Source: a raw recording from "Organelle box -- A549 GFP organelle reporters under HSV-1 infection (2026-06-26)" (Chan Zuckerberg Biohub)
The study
Live human lung adenocarcinoma cells (A549), each well carrying one GFP-tagged organelle marker, are left uninfected or given mCherry-tagged herpes simplex virus 1 (HSV-1) at MOI 3 and imaged on a spinning-disk confocal.

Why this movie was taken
It is one of 32 infected fields with this marker (wells B4, C4), alongside 9 uninfected fields (well A4); it was not chosen for what it shows. Top left: GFP-tagged ACTB, marking the actin cytoskeleton, as a maximum projection that may not span the whole cell depth. Top right: label-free phase, one plane. Bottom left: viral mCherry, reporting infected cells, one plane. Bottom right: Hoechst (DNA), one plane. There are 7 frames, at 0, 3, 6, 9, 12, 15 and 18 h after virus was added; 0.352 µm per pixel. Cells can move, divide or detach unseen between frames. Fluorescence is shown at fixed contrast with gamma 0.7, and the brightest parts can saturate. Bleaching, drift and focus are not corrected. Fields of one well may overlap and are not independent replicates.

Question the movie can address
Do the actin reporter, cell shape, viral mCherry signal and nuclear DNA stain change over 18 h after virus is added, and if so how and when?

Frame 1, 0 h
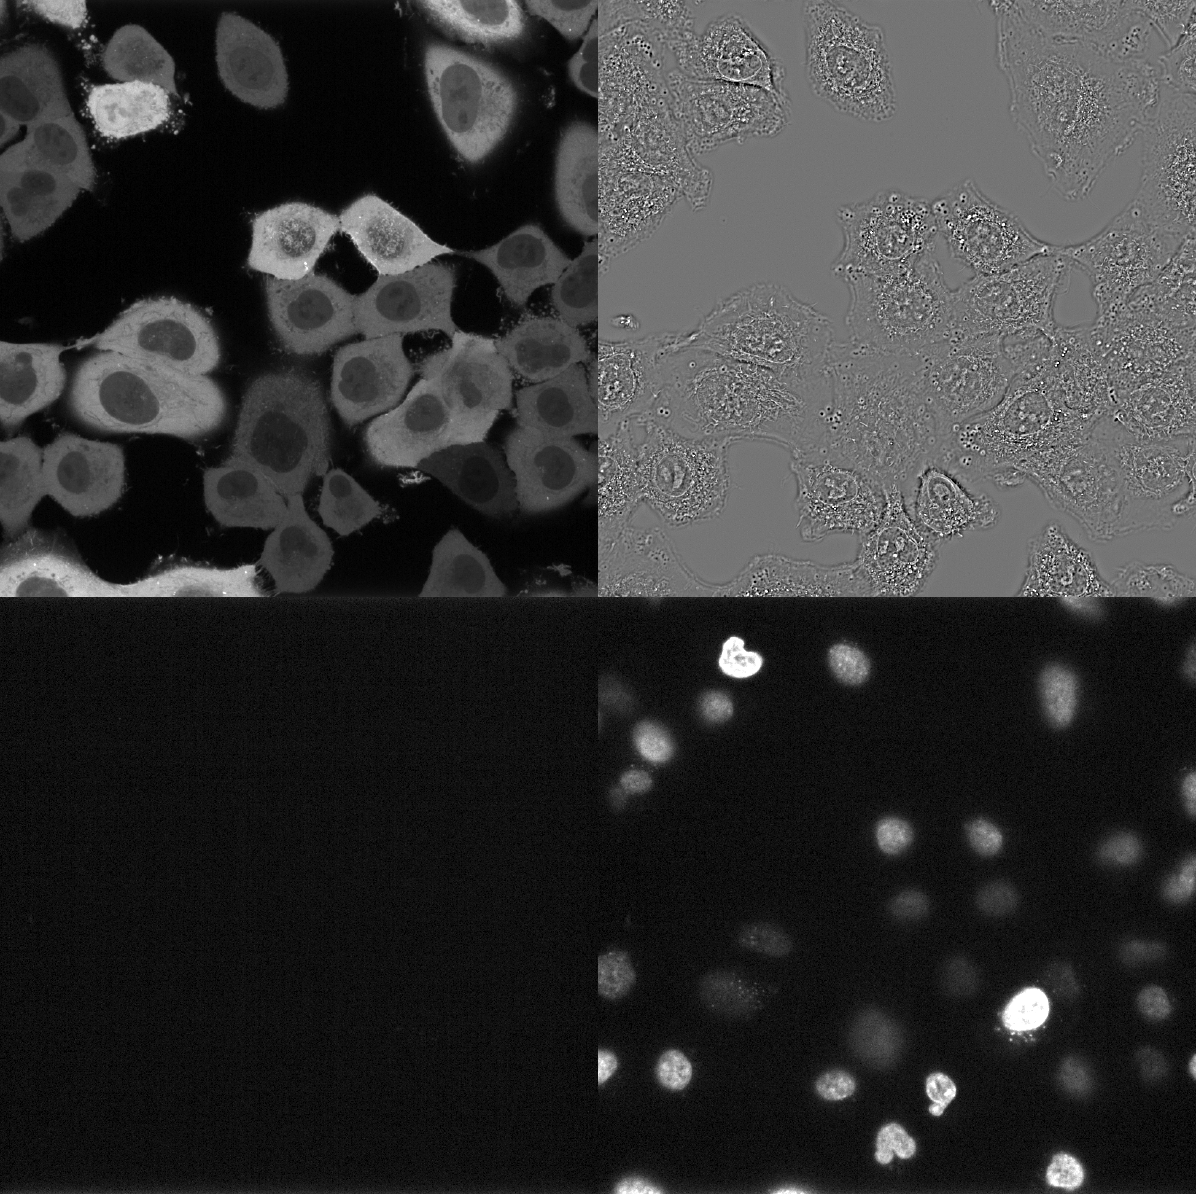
These A549 cells are lung epithelial-type cells that spread on the dish and hold their shape through actin, which cycles between soluble monomers and filaments in the cortex, protrusions and adhesion-linked bundles. GFP-ACTB reports both pools. Here it fills the cytoplasm almost evenly and is lower over most nuclei, so much of the tagged actin is probably monomeric or in meshwork too fine to resolve. The thin margins that phase shows extend well beyond the GFP signal, so this projection also misses flat, basal parts where stress fibres would lie. Filaments are clearest at edges, where one strongly expressing cell holds thin, finger-like fibres against its neighbour. Brightness differs greatly between cells, most simply because they express different amounts of reporter.

HSV-1 is known to deliver its genome to the nucleus, replicate there, push host chromatin aside and later round up the cell. The experiment asks whether actin, shape and DNA change as viral mCherry appears.

At 0 h no cell shows mCherry, as expected before viral genes are expressed; virus may already be binding, unseen. Most cells are flat, in islands joined by contacts and thin bridges. Hoechst staining is already uneven, with some lobed nuclei, one with a small satellite body, and a few very bright ones. One bright, indented nucleus belongs to the dimmer neighbour of a compact, very actin-bright cell, whose own nucleus stains weakly. These irregularities predate any viral effect and should not later be credited to infection.

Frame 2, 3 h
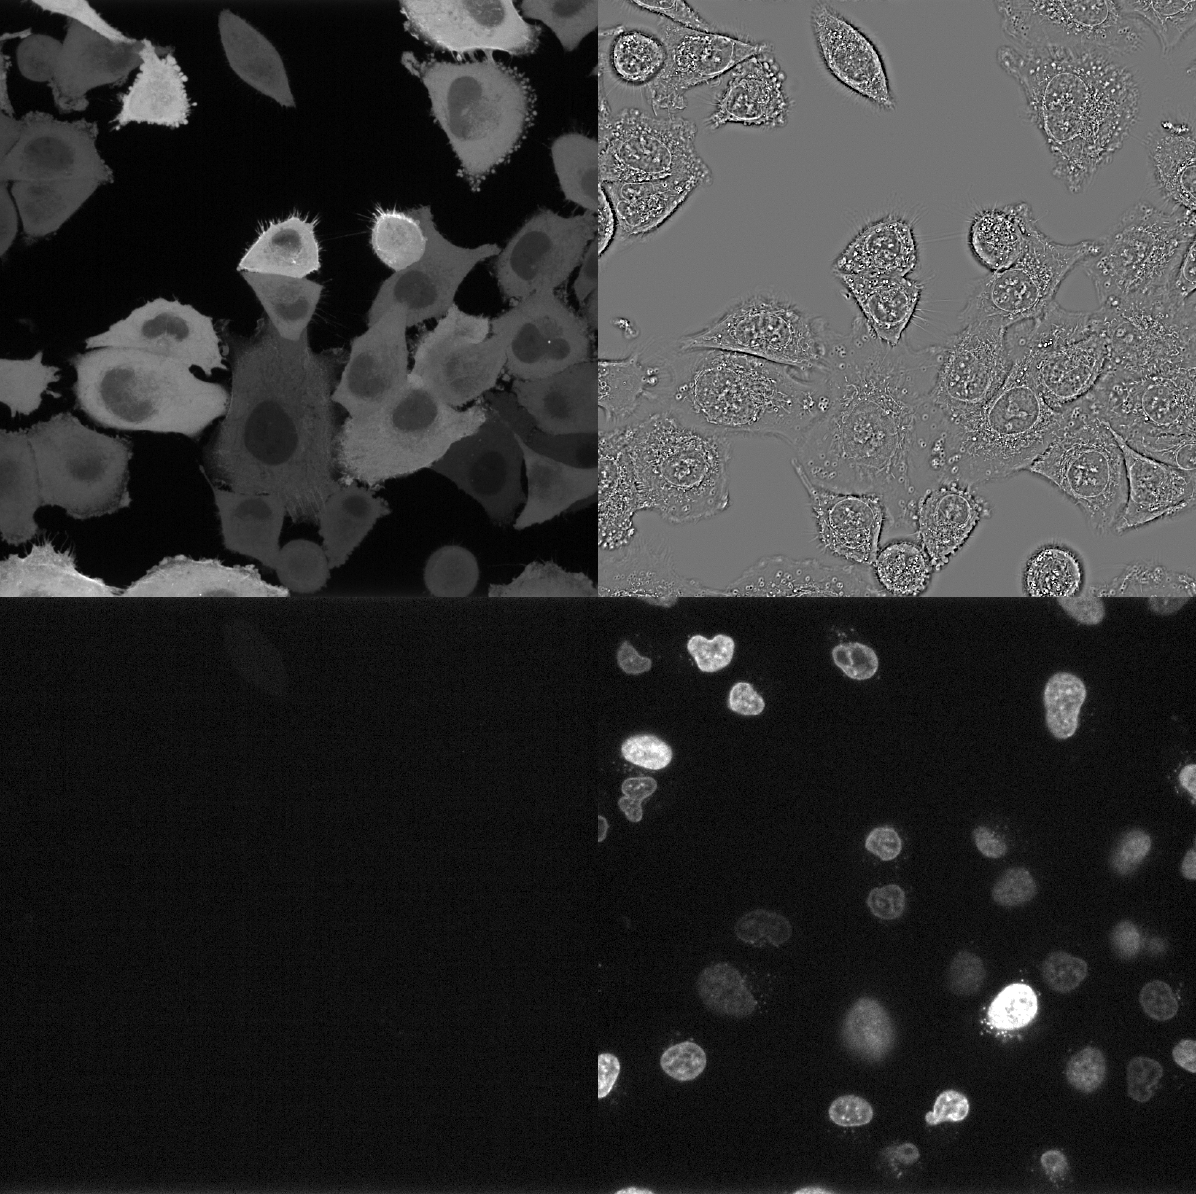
The first sign of viral gene expression appears: the isolated spindle-shaped cell gives very faint mCherry. Since 0 h it has narrowed from a broad polygon to a smooth, phase-bright spindle, so it has probably pulled in weakly attached edges. Its Hoechst now forms a rim around darker interior areas, as early viral replication compartments could produce, although the nuclei are also in sharper focus than at 0 h. Nuclei in two uninfected fields stay filled at this time.

Other cells retract or round without detectable mCherry. One strongly expressing cell became a ball with actin-rich cortex and thin spikes, probably retraction fibres left at old adhesions; its partner shrank too. At least three dimmer cells rounded, and none shows a clear metaphase plate. Cells in the uninfected fields spread over the same interval, so handling alone is an unlikely cause; infection before visible reporter, or another effect of the inoculum, fits better.

Meanwhile one large, dim cell shows streaks resembling stress fibres. Phase shows that it was already broad at 0 h, so the GFP projection probably now reaches its basal actin better; the cell need not have spread or built new bundles. It does keep a flat, fibre-bearing base, so actin is not simply collapsing.

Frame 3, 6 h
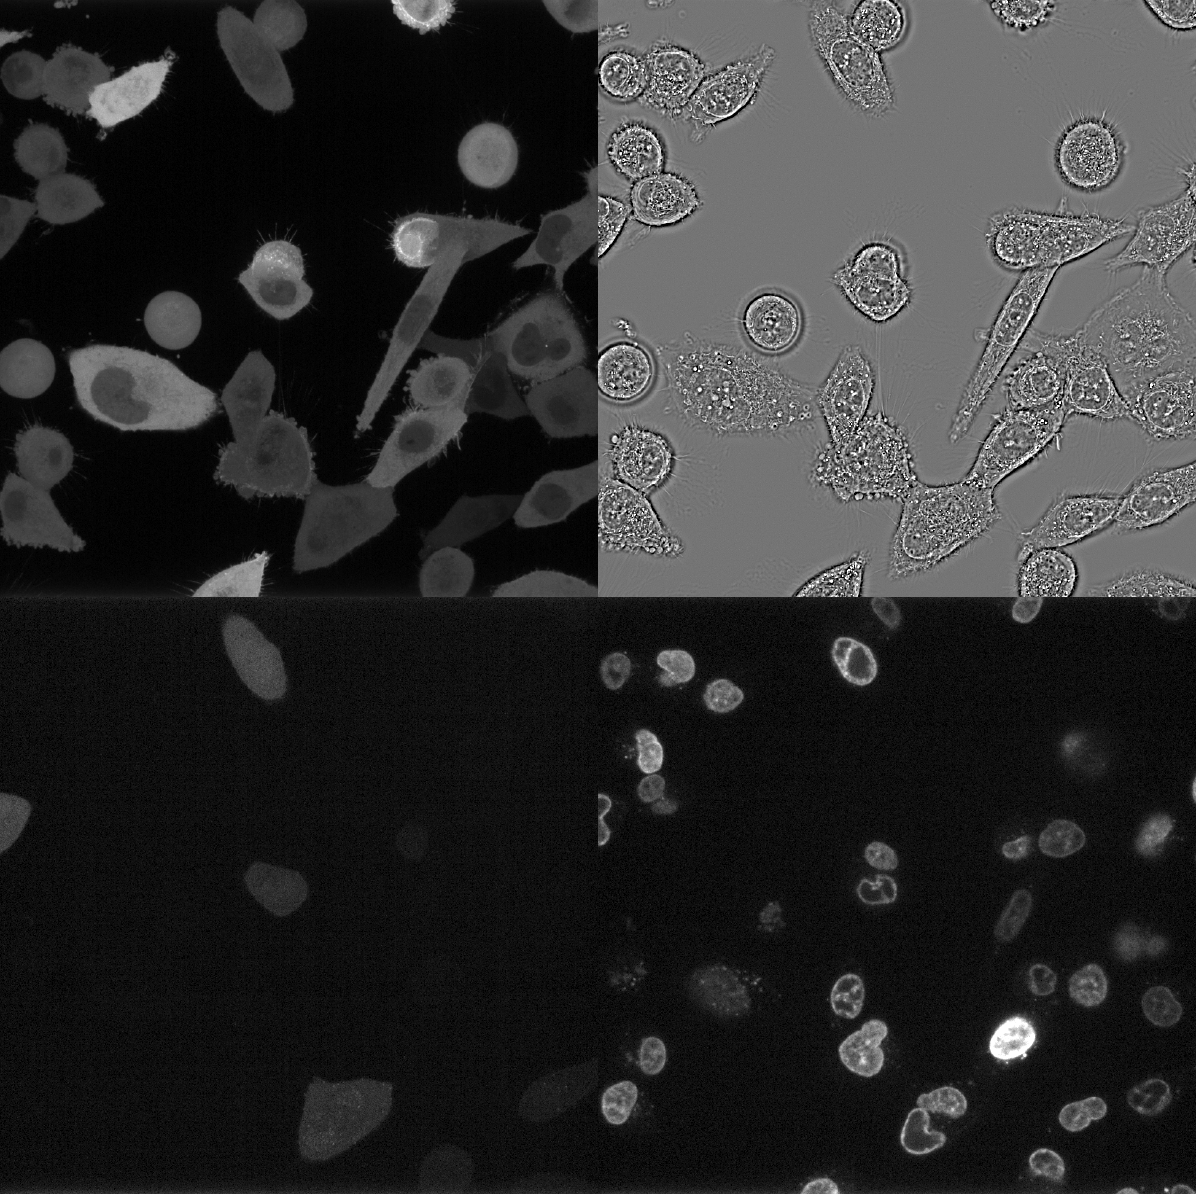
The infected population contracts sharply as viral gene expression spreads. The area covered by GFP-ACTB falls by nearly 40% between 3 and 6 h, while cells in two uninfected fields go on spreading, so infection or the inoculum is the likelier cause than handling. A broad cell became a sphere with retraction fibres, islands opened into spindles and balls, and the broad, streaked actin sheet seen at 3 h is gone. Contractile cortical actin and weakening adhesions probably drive this retraction.

At least four cells give clear mCherry, with fainter signal in a few others. The spindle cell has brightened, and its Hoechst-stained chromatin forms a rim and strand around dark interior spaces. The other clear mCherry cells, including the dimmer member of the central pair, also have rim-like or hollowed nuclei. Some mCherry-negative cells show the same pattern, but uninfected nuclei do not, so replication compartments may form before the reporter is detectable; the viral DNA itself is not identified.

One polygonal mCherry cell encloses two nuclei, one bearing the satellite lobe of a separate 3 h cell, so two cells may have fused. Several clear mCherry cells remain elongated or polygonal, so rounding does not track reporter brightness. Negative rounded cells may be at an early stage or outside the single mCherry plane.

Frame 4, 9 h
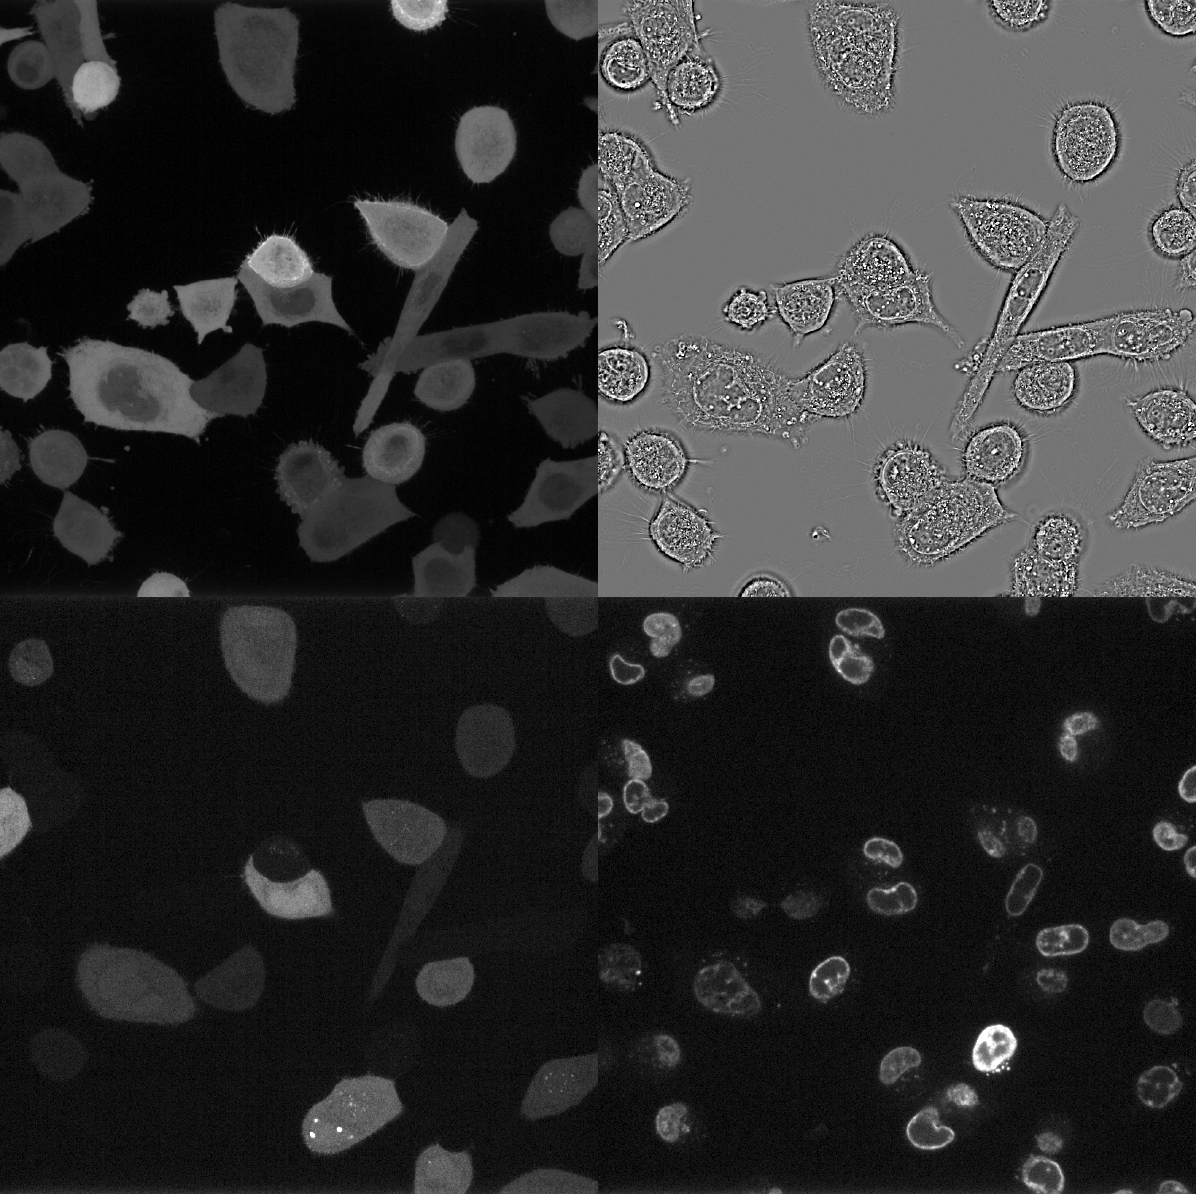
Viral gene expression has become the common state of this field, and neighbouring cells now appear to fuse. mCherry is clear in about a dozen cells, including the large, strongly expressing GFP-ACTB cell, which is still spread, and is faint with fine puncta in the strongly expressing member of the central pair.

The clearest fusion lies above the long thin cell. At 6 h a GFP-bright ball with faint mCherry sat against a dim, mCherry-negative cell. One outline now holds both nuclei, its GFP is even and intermediate between the two, total GFP is roughly conserved, and mCherry is uniform, as mixing of the two cytoplasms would produce. The early spindle cell has likewise absorbed its round, mCherry-negative neighbour into one broader outline with two nuclei and even mCherry, and a new elongated cell also contains two nuclei. HSV-1 entry and fusion glycoproteins are known to be able to join cells.

Many positive cells have rim-like or hollowed Hoechst. The polygonal cell has bright mCherry puncta at the margin of its crescent-shaped nucleus, possibly viral protein gathering at replication or capsid-assembly sites. The spiky sphere that was mCherry-negative at 6 h is now positive, so rounding can precede detectable reporter, yet the central pair's dimmer cell brightened while extending pointed processes.

Another 6 h sphere, with clumped Hoechst, is replaced by two smaller cells with faint nuclei and no clear mCherry, so it was probably mitotic. Actin remains cortical and in thin spikes, with no general loss.

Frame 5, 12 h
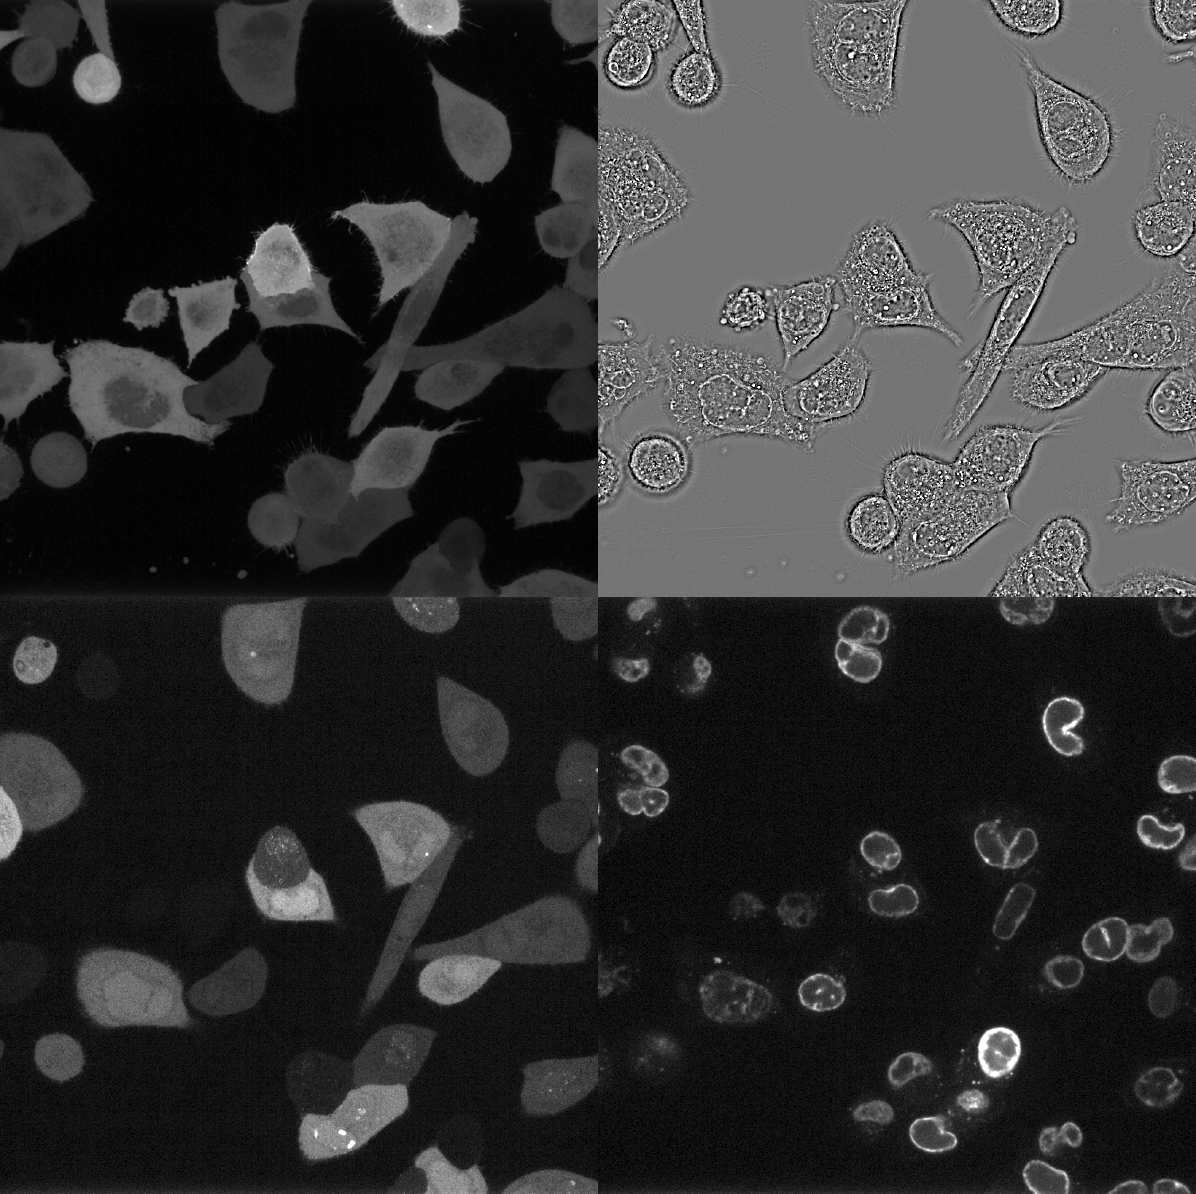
Infected cells are expressing more of the viral reporter while some regain spread area, so late gene expression and cell rounding are separable here. mCherry rises in nearly every positive cell and appears faintly in new ones, including both presumed mitotic daughters. The strongly actin-expressing member of the central pair, faintly positive at 9 h, is now clearly so, with many fine puncta. In its partner, the large actin-expressing cell and others mCherry stands out in the nucleus, probably as viral protein accumulates there, and the polygonal cell's bright nuclear puncta have become larger.

Rounded cells reattach: one becomes a teardrop, and the cell with very bright Hoechst extends a spiky process. Their actin still drives protrusion and adhesion. Many nuclei show sharper Hoechst rims around dark interiors, one with a central bar, and the large cell's nucleus has grown. Both fit enlarging replication compartments, which are known to push chromatin to the periphery as the nucleus swells (PMC6832731).

At the left edge, outlines that phase separated at 9 h have become one multinucleate sheet with even mCherry, probably another fusion. The two nuclei of the fused cell above the long thin cell now abut. The central pair's sharp mCherry boundary argues against cytoplasmic mixing there.

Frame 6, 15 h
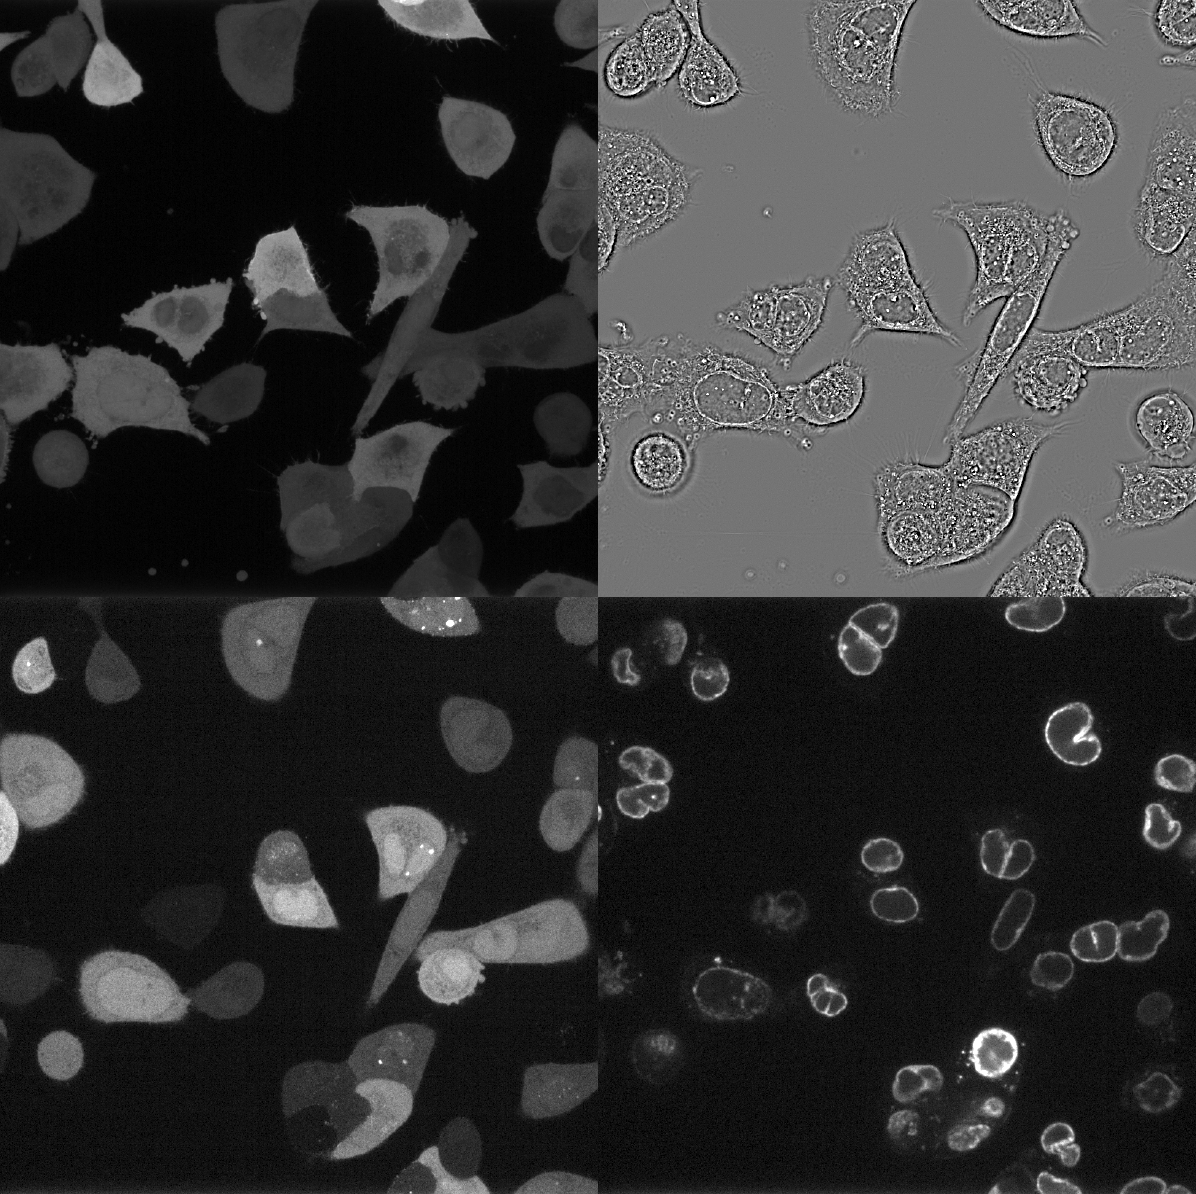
Infection enters a later stage in which the barrier between nucleus and cytoplasm seems to change. In the large actin-expressing cell the nucleus held about half as much GFP-ACTB as the cytoplasm at 12 h and now matches it: nuclear signal has risen by about half while cytoplasmic signal has fallen, in a cell that is still spread. Uninfected nuclei keep excluding the reporter. Actin may have leaked in through an impaired nuclear envelope, which is reported late in HSV-1 infection (PMC6584977), or been imported or retained; neither is shown here. Its Hoechst is now largely a thin rim, consistent with a replication compartment filling an enlarged nucleus.

Nuclear mCherry enrichment, already present in this cell, now appears in the elongated cell and strengthens in the fused cell above the long thin one, which gains further bright puncta, possibly viral assemblies.

The bright oval cell beside the elongated one has rounded and blebbed, probably as contractile cortex detached locally from the membrane. The large cell's polygonal neighbour contracts, its nucleus now compact and lobed. The 12 h teardrop lost its tail, yet another ball spread and gained mCherry, so rounding is still not uniform.

The two presumed mitotic daughters now share one outline with two nuclei and even mCherry: fusion or incomplete division. In the lower cluster, a dim round cell now lies over or indents the polygonal cell, whose large puncta are gone or out of plane. The central pair's mCherry boundary stays sharp, so contact alone does not cause mixing.

